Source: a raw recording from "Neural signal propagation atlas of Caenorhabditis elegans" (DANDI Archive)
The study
The authors stimulate single head neurons of immobilized, awake C. elegans, one at a time about every 30 s, while imaging calcium across the head, to measure how activity passes between neurons and compare this with the anatomical wiring.

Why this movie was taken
It is an excerpt of one of 113 recordings of wild-type-background animals made to build the atlas; it was not chosen for what it shows. A young adult (strain AML462) expresses nuclear GCaMP6s (brighter with more calcium) and the light-activated actuator GUR-3/PRDX-2 throughout its neurons. Left: fluorescence; small spots are neuronal nuclei. Right: dF/F against the first 7 s, orange up, blue down, saturating at ±100%. A ring marks the laser's aim from 3 s before a pulse, red during it: VB2 at 7.3-7.8 s, VB1 at 38.2-38.7 s. The clip lasts 58.99 s at 2 volumes/s. Each frame is a maximum projection of about 25 planes, so depth is lost; right-panel frames are averaged with the previous one. Motion and bleaching are uncorrected: movement gives paired orange and blue edges, and a flash only during a pulse can be laser artefact. Scale not recorded; the view may be rotated or mirrored.

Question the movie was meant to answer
Does calcium change in the targeted neuron or in others after each pulse, and if so, where, when and in which direction?

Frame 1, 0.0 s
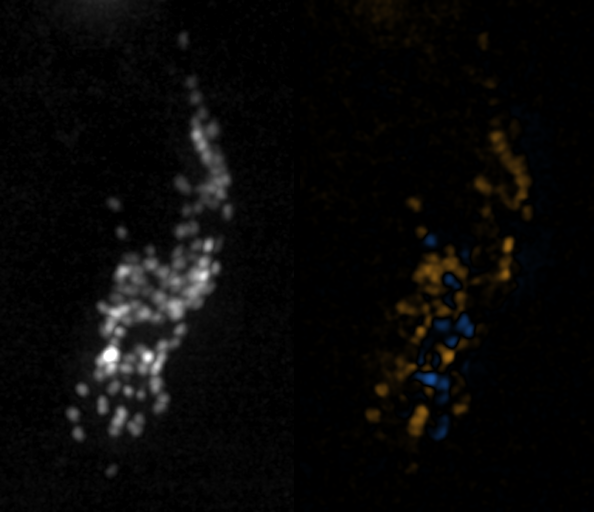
The head nervous system of an immobilized, awake worm is imaged before any stimulus, with each spot a neuronal nucleus whose GCaMP6s brightness reflects both its calcium and its expression level. The nuclei-poor gap in the crowd is probably the nerve ring, the neuropil where head neurons synapse. If so, the sparser nuclei on one side are the anterior ganglion toward the nose, the dense mass on the other holds the lateral and ventral ganglia, and the narrow chain beyond is the retrovesicular ganglion leading into the ventral cord, where VB1 and VB2 normally lie.

From other work, VB neurons are cholinergic motor neurons that excite ventral body muscle during forward movement and couple electrically to the premotor interneuron AVB (PMC2694797). Light on GUR-3/PRDX-2 should depolarize VB2, then VB1, admitting calcium and possibly driving partners through synapses, gap junctions or neuropeptides.

No pulse has been given. Many nuclei, including the chain, sit above their seven-second average, and others around the gap and anterior to it sit below. This first volume has no predecessor to be averaged with, so these widespread offsets probably reflect how one depth sweep samples the nuclei rather than ongoing activity, bleaching or an approaching calcium rise.

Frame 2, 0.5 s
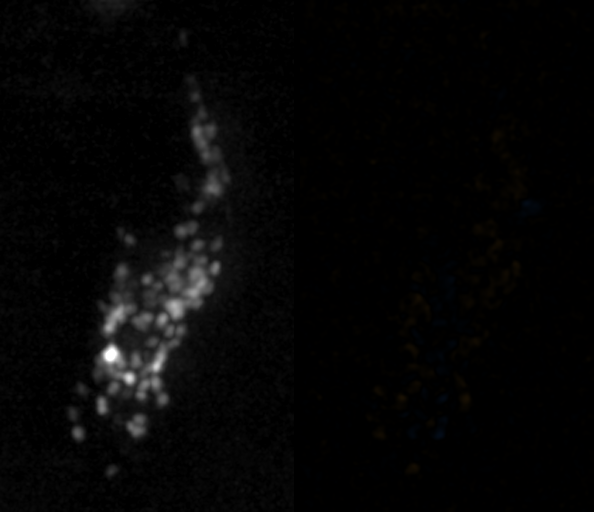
The head neurons show no calcium event in this half second, and once successive volumes are averaged most nuclei sit close to their baseline, including those in the retrovesicular chain where VB1 and VB2 should lie. The raw fluorescence still differs: a bright nucleus beside the presumed nerve-ring gap drops out, another just anterior to it stands out, and several isolated nuclei fade, while the brightest nucleus beside the gap persists. Nuclear GCaMP6s usually takes a second or more to decay, so such simultaneous gains and losses are unlikely to be calcium. Alternate volumes probably sample slightly different depths, and their opposite deviations cancel when averaged.

With no stimulus yet, the network looks quiet, a cleaner baseline for judging VB2 and its partners.

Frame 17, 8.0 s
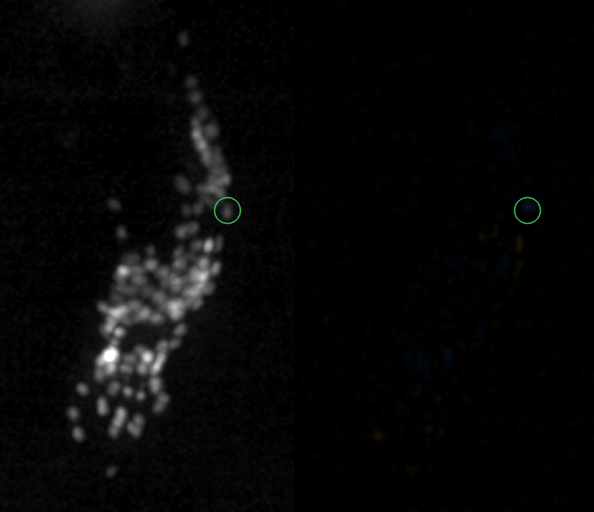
VB2 shows no detectable calcium rise just after its stated pulse. Its dim nucleus, near the start of the chain, is as bright as it was before, and its position supports reading the chain as the retrovesicular ganglion. Nuclear GCaMP6s reports calcium late, so a weak or delayed response remains possible.

A brief glow appeared beside VB2 at 5.5 s and doubled the light from its nucleus at 6.0 s, before the stated pulse, and was gone by 7.0 s. Its diffuse spread past the nucleus and instant disappearance suggest laser light more than a calcium transient. If so, the timing is offset and the light ended about 2 s ago rather than 0.2 s. Because the glow falls within the baseline window, it slightly raised VB2's reference, which would explain why VB2 sat a little below baseline from the start; that small deficit is not evidence of inhibition.

One chain neuron beyond VB2 has been dimming gradually since the clip began, by about a fifth so far. The loss was under way before the glow, so the light did not start it. Other neurons, including presumed partners, show only faint, scattered changes no larger than the earlier flicker, so no propagation is visible yet.

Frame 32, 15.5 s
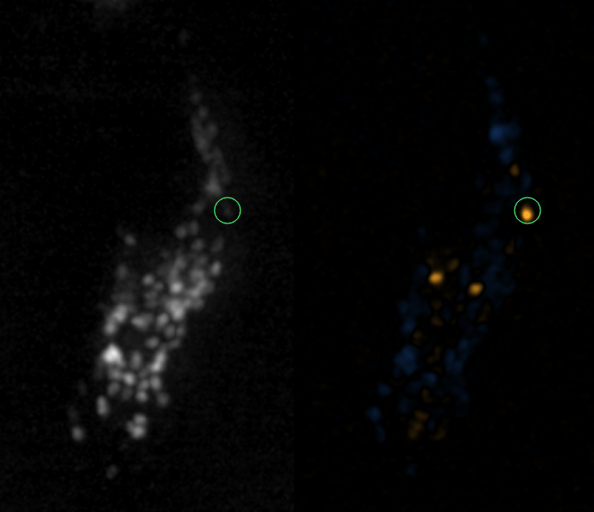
VB2 now shows a clear calcium rise, so the silence just after the pulse was latency rather than failure. Its nucleus begins to brighten at 9.0-10.0 s, doubles by 11.0 s and is more than three times its baseline by 13-15 s, long after any laser light, which rules out a flash. If the 5.5-6.0 s glow was the laser, the delay is about three seconds; slow GUR-3/PRDX-2 signalling and calcium entry to the nucleus could explain it.

Two neurons in the dense ganglia behind the presumed nerve ring also gain calcium. The one on VB2's side follows from 11.0 s, the other from 12-13 s, doubling by 15.0 s. They could be a left-right pair such as AVB, VB2's electrical partner, but their identities are unproven. VB1's nucleus, farther along the chain, gains about a third from 13.0 s. Motor neurons of one class can share gap junctions (PMC2694797), so spread from VB2 is plausible; a spontaneous shift in the locomotor network recruiting all four would look similar.

The chain neuron that was already dimming keeps losing signal steadily, so VB2 did not start its decline. The broader dimming at 15.5 s, including VB2's near-disappearance in raw fluorescence, probably reflects a depth shift, not network-wide inhibition.

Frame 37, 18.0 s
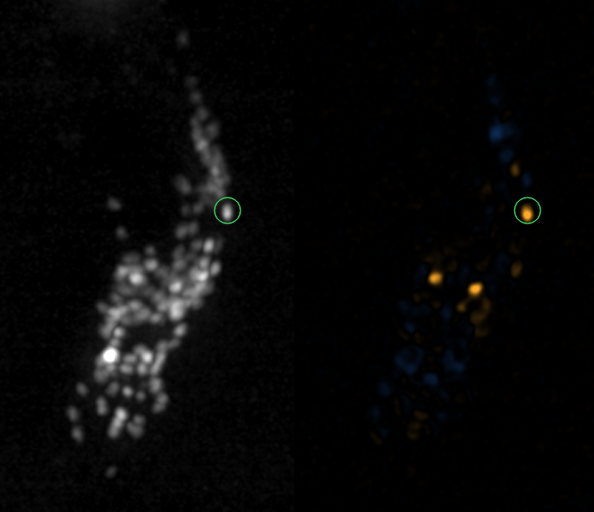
VB2 and the two responding ganglion neurons remain in a prolonged high-calcium state, still well above baseline about 10-12 s after the light. Slow GUR-3/PRDX-2 signalling or recurrent excitation among coupled neurons could sustain this; slow nuclear calcium clearance probably contributes. VB1's nucleus keeps its weaker gain, nearly half above baseline by 18.0 s. VB2 reappears brightly in every other volume, supporting alternating depth sampling as the cause of its apparent loss at 15.5 s.

The partners differ: the ganglion neuron on VB2's side strengthens gradually, while the other holds. That neuron and VB2 dip together at 17.0-17.5 s and recover by 18.0 s; the two averages share one slightly displaced volume, so this is probably movement, not synchronized calcium decay.

A nucleus between VB2 and the dense ganglia, which had begun to gain by 12.5 s, brightens again from 16.5 s after a lapse and is about half above baseline, perhaps a weaker recruit. Broad dimming has eased, but the chain neuron beyond VB2 has lost more than half its starting fluorescence. Its smooth fall, with no neighbour gaining in exchange, suits falling calcium better than displacement, though it began before VB2 was lit.

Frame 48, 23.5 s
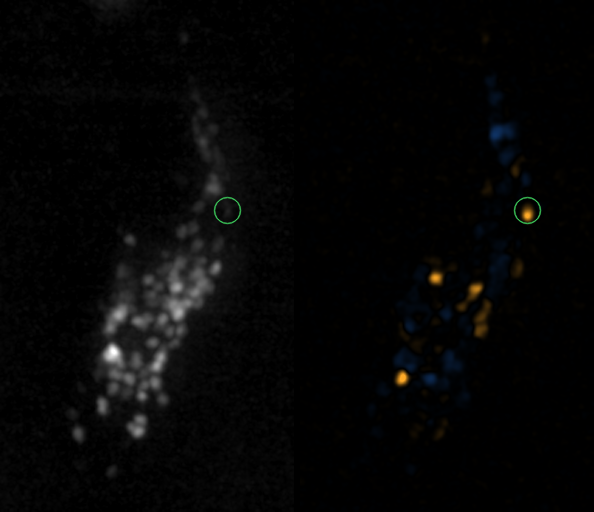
A fourth strong calcium response emerges, in a neuron just anterior to the presumed nerve ring, beside the brightest nucleus. It is absent at 20.0 s, more than doubled by 21.0 s and over three times baseline by 23.0 s, some 13-16 s after VB2's stated pulse. Its raw fluorescence rises while the surrounding nuclei barely move, so movement alone is an unlikely cause. Such a late, abrupt onset fits slow peptide signalling, a polysynaptic route or a spontaneous event; it need not have been evoked by VB2.

A slower gain builds in a neuron beside the ring on VB2's side, from about 20 s and close to doubled at 23.0 s. VB2, the two ganglion neurons and, more weakly, VB1 stay elevated. VB2 and the ganglion neuron opposite it dip at 19.0 s and recover by 20.0 s, probably through displacement. The ganglion neuron on VB2's side weakens slightly by 23.5 s, while two nuclei next to it, toward the ring, have gained too, one by more than half; they are too crowded to exclude overlap. VB2 disappears from raw volumes only in the alternate depth phase, so it has not switched off. The chain neuron beyond it is still falling.

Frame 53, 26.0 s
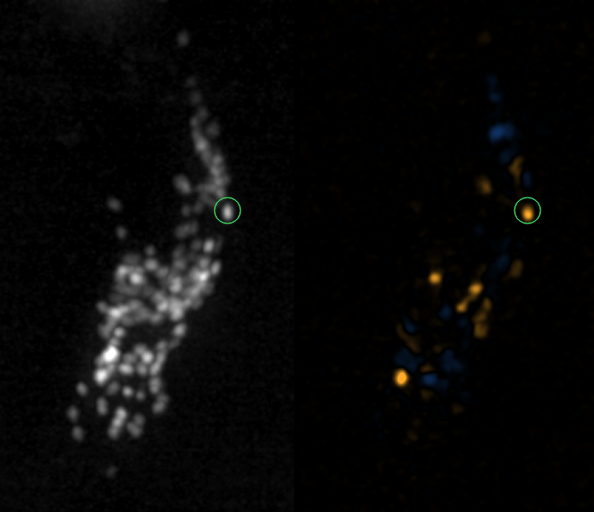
VB2 and its three strongest co-active neurons hold a plateau, while weaker activity spreads to neurons around them. VB2 and the late-responding neuron anterior to the presumed nerve ring stay strongly elevated. Both nuclei are bright in the raw volumes at 24.0, 25.0 and 26.0 s and faint or missing in those between, so they are revealed by one depth phase rather than oscillating in calcium.

A plateau this long outlasts GCaMP6s decay as usually measured, so continuing calcium entry is likely, through persistent GUR-3/PRDX-2 signalling in VB2 and network drive or intrinsic activity in the others. The ganglion neuron opposite VB2's side weakens at 24.0-25.5 s and recovers by 26.0 s, while the one on VB2's side holds. If they are a left-right pair, they are not tightly locked.

The neuron beside the ring on VB2's side is near twice baseline at 24-25 s, with a dip at 26.0 s. A second anterior neuron has climbed to about one and a half times baseline, and a nucleus flanking the chain near VB2, gaining since about 21 s, reaches about twice at 26.0 s. These gradual gains could be slow recruitment or an unrelated drift in network state. The chain neuron beyond VB2 is down to about a third of its starting level.

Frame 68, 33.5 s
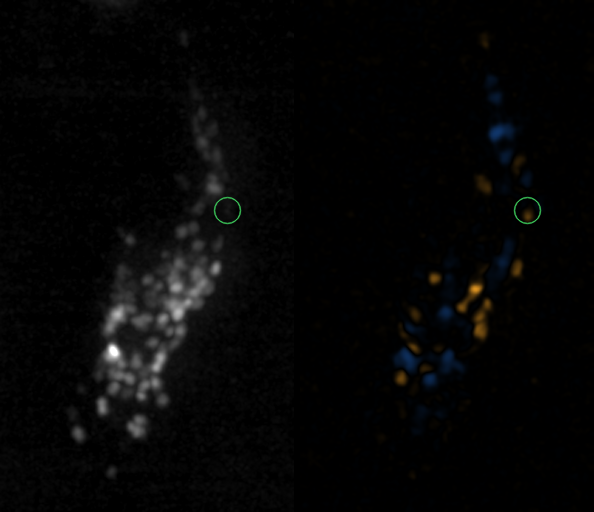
VB2's long calcium plateau is ending. VB2 is still strong at 28.5 s, clearly weaker by 30.0 s and keeps only about two-fifths of its peak rise at 33 s. The late-responding neuron anterior to the presumed nerve ring falls over the same period, and both also dim in raw volumes of the same depth phase (26-27 s versus 30-32 s), so this is probably falling calcium. Their onsets were about ten seconds apart, so the shared decline hints at a common network state ending, though coincidence is possible.

Not everything declines. The ganglion neuron on VB2's side stays strongly elevated, arguing against bleaching as the sole cause and suggesting that its activity is not simply following VB2's. The neuron beside the ring on VB2's side and the second anterior neuron keep climbing, to more than twice baseline by 32.0 s, and a nucleus on the ring's other flank gains by about a third.

The ganglion neuron opposite VB2's side and the second anterior neuron both dip at 30.0 and 33.0 s. They dimmed together in some volumes even before any light, so these dips are probably depth shifts rather than calcium loss. The network is therefore not at rest before VB1's pulse.

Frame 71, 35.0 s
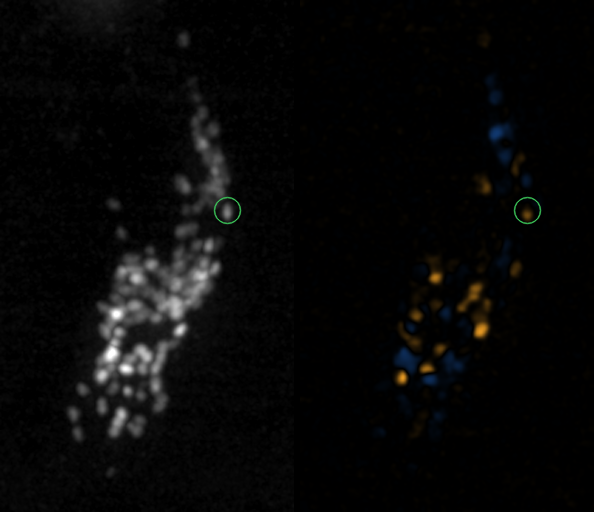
The network holds a raised, uneven state before VB1's pulse, so whatever is active now does not depend on VB1. VB2 keeps a modest, nearly steady elevation, about twice its starting brightness in the depth phase that shows it. It shows in raw signal at 34.0 and 35.0 s and fades between, which is depth sampling again rather than oscillation. VB1 itself has settled to a slight residual gain.

The late-responding anterior neuron, its second companion and the ganglion neuron opposite VB2's side all look stronger at 35.0 s than at 33.5 s. These cells brighten and dim together whenever the sampled depth shifts, so most of the gain is probably return from displacement rather than renewed activity, and it does not contradict a fall in the first neuron's calcium. The neuron beside the ring on VB2's side stays at about twice baseline.

The ganglion neuron on VB2's side softens in raw signal, from about 70 to 53 counts between 33.0 and 35.0 s, a change the depth shift does not explain, so its calcium may be easing. The chain neuron beyond VB2 remains low, with its decline now levelling off.

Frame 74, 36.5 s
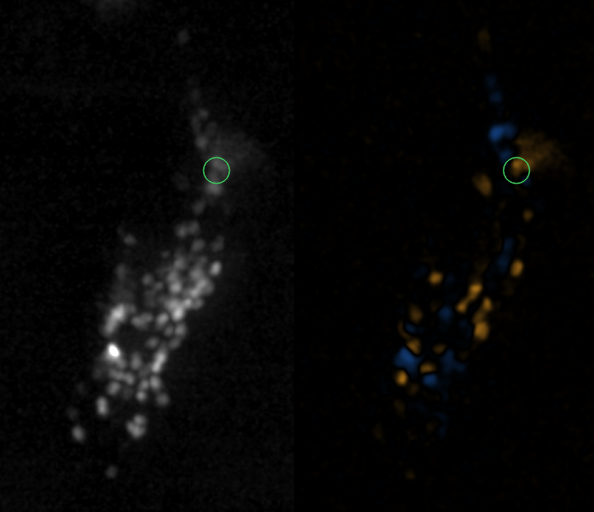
VB1 has probably just been illuminated, but neither it nor its partners yet show an interpretable calcium response. A diffuse glow appears at VB1 in the raw signal only at 36.5 s and spreads well past the nuclear chain, so it looks like stray laser light rather than GCaMP6s reporting calcium. It comes about 1.7 s before the stated pulse, nearly the same lead as the glow beside VB2, which strengthens the case for a timing offset. Most other pulses checked in this dataset brighten the target at the stated time, so the lead seems particular to this recording. VB2's calcium then began to rise about three seconds after its light.

Meanwhile the late-responding anterior neuron, the neuron beside the ring and the ganglion neuron opposite VB2's side all soften at 36.5 s. The brightest nucleus and many others are also faint in that volume, so displacement is the likelier cause. VB2 holds a low elevation. The nucleus flanking the chain is steady at nearly twice its starting level. The one between VB2 and the dense ganglia gains by 36.0 s, before the glow, so it started without VB1; spontaneous activity or lingering drive could explain it.

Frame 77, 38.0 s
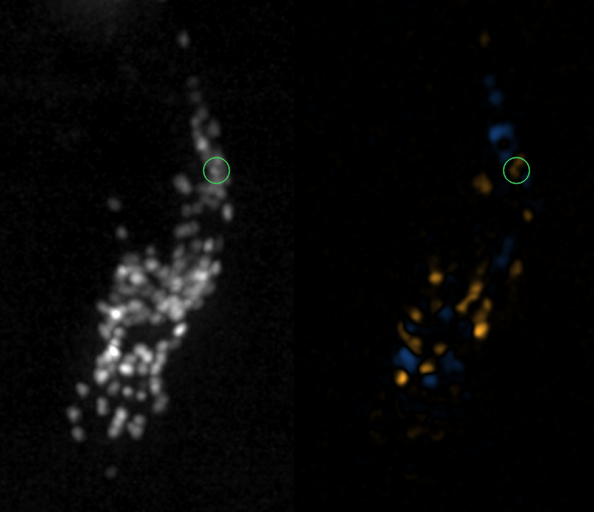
VB1 shows no sustained calcium rise yet, although its light has probably already come and gone. Its nucleus brightens within the target at 37.0 s, after the diffuse glow has left the raw signal, but by 38.0 s, in the same depth phase, it is back to its level of 36.0 s. The weak dF/F that remains was largely there before the light, since VB1 was already slightly above its starting level. GCaMP6s bound to nuclear calcium would normally fade more slowly, so the brightening is probably the tail of the laser pulse; a tiny transient cannot be excluded. VB2 needed about three seconds to respond, so VB1's silence about a second after the light is not failure.

The neuron beside the ring on VB2's side looks stronger again, with its raw signal higher at 38.0 than at 37.0 s. The late-responding anterior neuron also regains dF/F, more modestly. Both were fluctuating before VB1's light, partly with sampled depth, so ongoing activity or displacement explains them as well as propagation does. VB2 holds its low elevation, and the chain neuron beyond it stays low.

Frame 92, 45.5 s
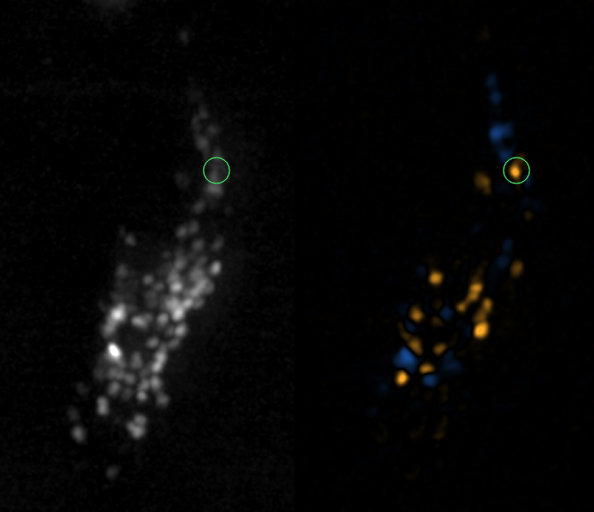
VB1 now shows a sustained calcium rise, so its silence after the light was latency, as it was for VB2. Its nucleus is weak at 39.0 s, above that by 40.0 s, clear by 43.0 s and still strengthening at 45.5 s. Raw fluorescence in the same depth phase nearly doubles between 39.0 and 45.0 s, and the signal stays within the target long after the laser light, which rules out a flash. Counted from the apparent light, VB1's delay of about three seconds matches VB2's, which favours slow GUR-3/PRDX-2 activation plus gradual nuclear calcium entry, though network drive could contribute.

VB2 does not follow: it slips further toward baseline from 41 s, so VB1's rise does not visibly re-excite it, even though VB1 had gained weakly while VB2 was active. The neuron beside the ring on VB2's side strengthens by about a fifth between 39.0 and 43.0 s, alongside VB1, but it has been climbing since well before VB1's light. The late-responding anterior neuron dips at 42.0 s and recovers, as its companions do, during a slight depth shift. Because no clearly silent neuron switches on, propagation from VB1 is not evident yet.

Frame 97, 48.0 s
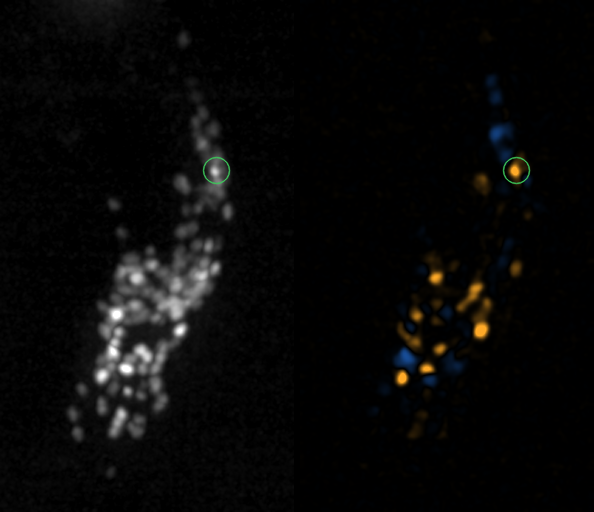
VB1 holds its calcium rise as a plateau about 11 s after its apparent light, with no clear propagation yet. Its nucleus stays bright in every volume of the depth phase that reveals it and remains confined to the target. As with VB2, so long a signal suggests continuing calcium entry, probably through slow GUR-3/PRDX-2 signalling, with network drive possible.

The late-responding anterior neuron, its second anterior companion and the ganglion neuron opposite VB2's side all weaken at 46.0-46.5 s and recover by 47.0 s, with a milder dip in VB1. The two averages share one volume, so a small displacement explains this better than a synchronized pause in activity.

By 48.0 s these three neurons are somewhat brighter than before the dip, and brighter than at 35.0 s, when the sampled depth was similarly favourable, so some of the gain may be real. The neuron beside the ring on VB2's side is also stronger than before VB1's light. All four were already active by then, so ongoing network activity explains them as well as weak drive from VB1. VB2 remains near baseline, giving no sign that VB1 excites it, and the chain beyond VB1 stays low.

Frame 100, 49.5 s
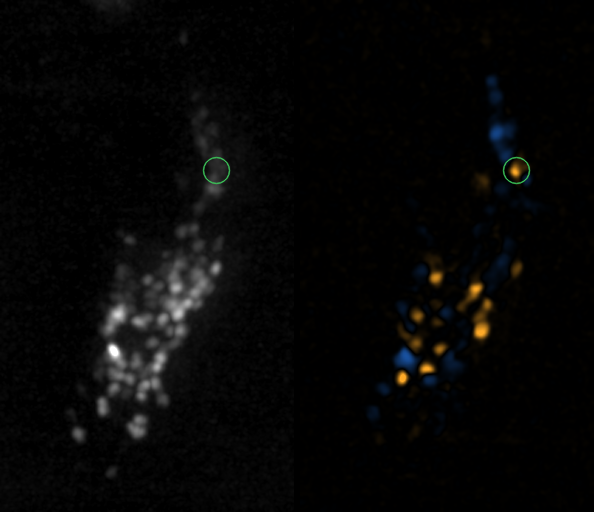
VB1 stays in its high-calcium state more than 10 s after its light, and nothing suggests that its activity has recruited another neuron. Its nucleus is about as bright at 49.0 s as at 48.0 s, in matching depth phases, so calcium is neither climbing nor clearly falling. Continued entry through slow GUR-3/PRDX-2 signalling probably still balances clearance.

The weaker signals at 49.5 s are unlikely to mean that activity is ending. VB1, the neuron beside the ring on VB2's side and the nucleus flanking the chain all soften together, while faint deficits appear in the anterior and dense ganglia. In raw fluorescence many nuclei are also dimmer than at 48.5 s, yet one bright nucleus beside the ring persists. So abrupt and uneven a change suits a small depth displacement better than network-wide inhibition or nuclear calcium decay.

Both active anterior neurons remain elevated, as they were before VB1's light, and no strong new response appears.

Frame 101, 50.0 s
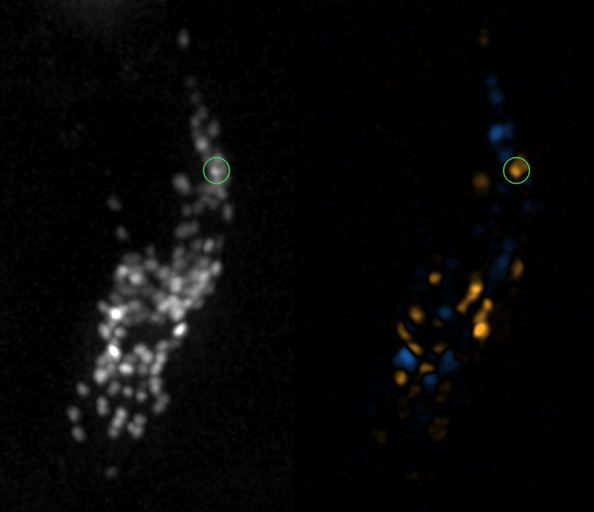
VB1 keeps its raised calcium about 13 s after its apparent illumination, still with no convincing new recruit. Its nucleus reappears in the depth phase that reveals it, as bright in raw signal as at 49.0 s, and its dF/F stays well above baseline, supporting the view that its softening at 49.5 s was displacement rather than the end of the response. The many nuclei that return across the head in raw fluorescence mark the same depth alternation, not network-wide excitation.

The neuron beside the ring on VB2's side also holds its activity, bright in both raw signal and dF/F. The late-responding anterior neuron, its second companion and the ganglion neuron opposite VB2's side all fall sharply together, losing roughly a quarter to two-fifths of their raw brightness since 49.0 s. The same cells have dimmed and recovered together before, even in the baseline, while the brightest nucleus beside the ring is brighter than at 49.0 s, so a depth shift is likelier than a shared loss of calcium. None of this shows inhibition by VB1, and VB2 is still not re-excited.

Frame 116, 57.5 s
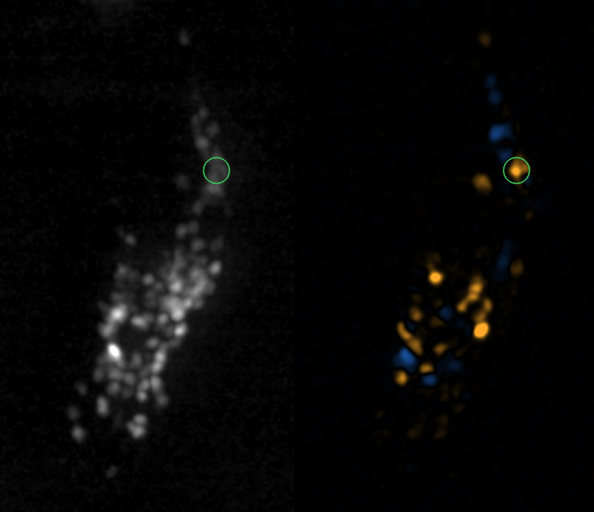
VB1 keeps its calcium high about 20 s after its apparent illumination, without a visible decline. It reappears at similar raw brightness from 50.0 to 57.0 s whenever the depth phase reveals it, so its absence from raw signal at 57.5 s is sampling, not silence. VB2's rise also lasted roughly this long, suggesting that sustained GUR-3/PRDX-2 signalling, perhaps with network drive, keeps calcium entering.

The ganglion neuron opposite VB2's side gains dF/F by 52.5 s, eases at 53.0-53.5 s and is strong again by 57.0-57.5 s. Its raw signal follows the same course and is brightest at 57.0 s, when its usual companions in the depth shifts are not, so renewed activity is likelier than displacement. It was active long before VB1, so this does not establish propagation.

The late-responding anterior neuron recovers at 51.0-52.0 s, then drops at 53.0 s and regains only part of its strength by 57.5 s. Depth shifts account for some of this, but a lasting loss of about a quarter suggests that its calcium is easing. The neuron beside the ring on VB2's side stays at about three times baseline, while VB2 shows no clear re-excitation.

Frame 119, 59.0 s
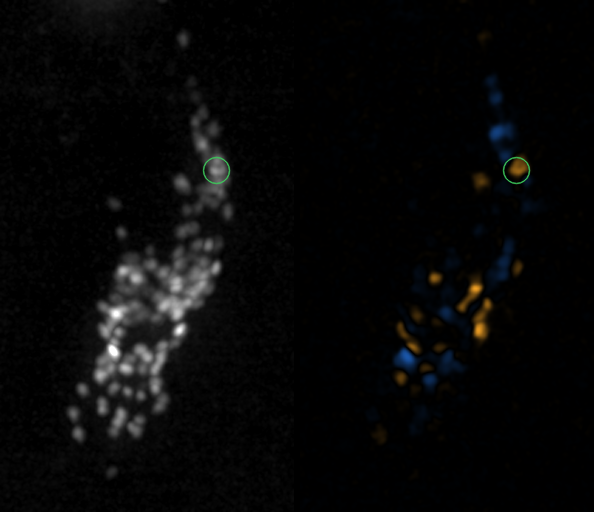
VB1 probably remains in its high-calcium state as the clip ends, about 22 s after its apparent illumination, although its response weakens at 59.0 s. Its nucleus is also somewhat dimmer at 59.0 than at 58.0 s in the same depth phase, so falling calcium is possible. However, the ganglion neuron opposite VB2's side and both anterior neurons dim with it, while the brightest nucleus beside the ring brightens. That combination resembles the earlier reversible depth shifts more than shared inactivation.

The neuron beside the ring on VB2's side softens but stays active, as does the ganglion neuron on that side. VB2 is not re-excited.

Overall, both targeted neurons respond with slow, sustained calcium rises about three seconds after their apparent light. Activity elsewhere, including a weak gain in VB1, follows VB2's pulse but could be spontaneous, and VB1 shows no convincing downstream recruit. The chain neuron beyond them has lost about three quarters of its signal, a real decrease by its smoothness and fixed position, but it began before VB2's light and so is not evoked inhibition. Repeated pulses with motion correction would be needed to establish propagation.

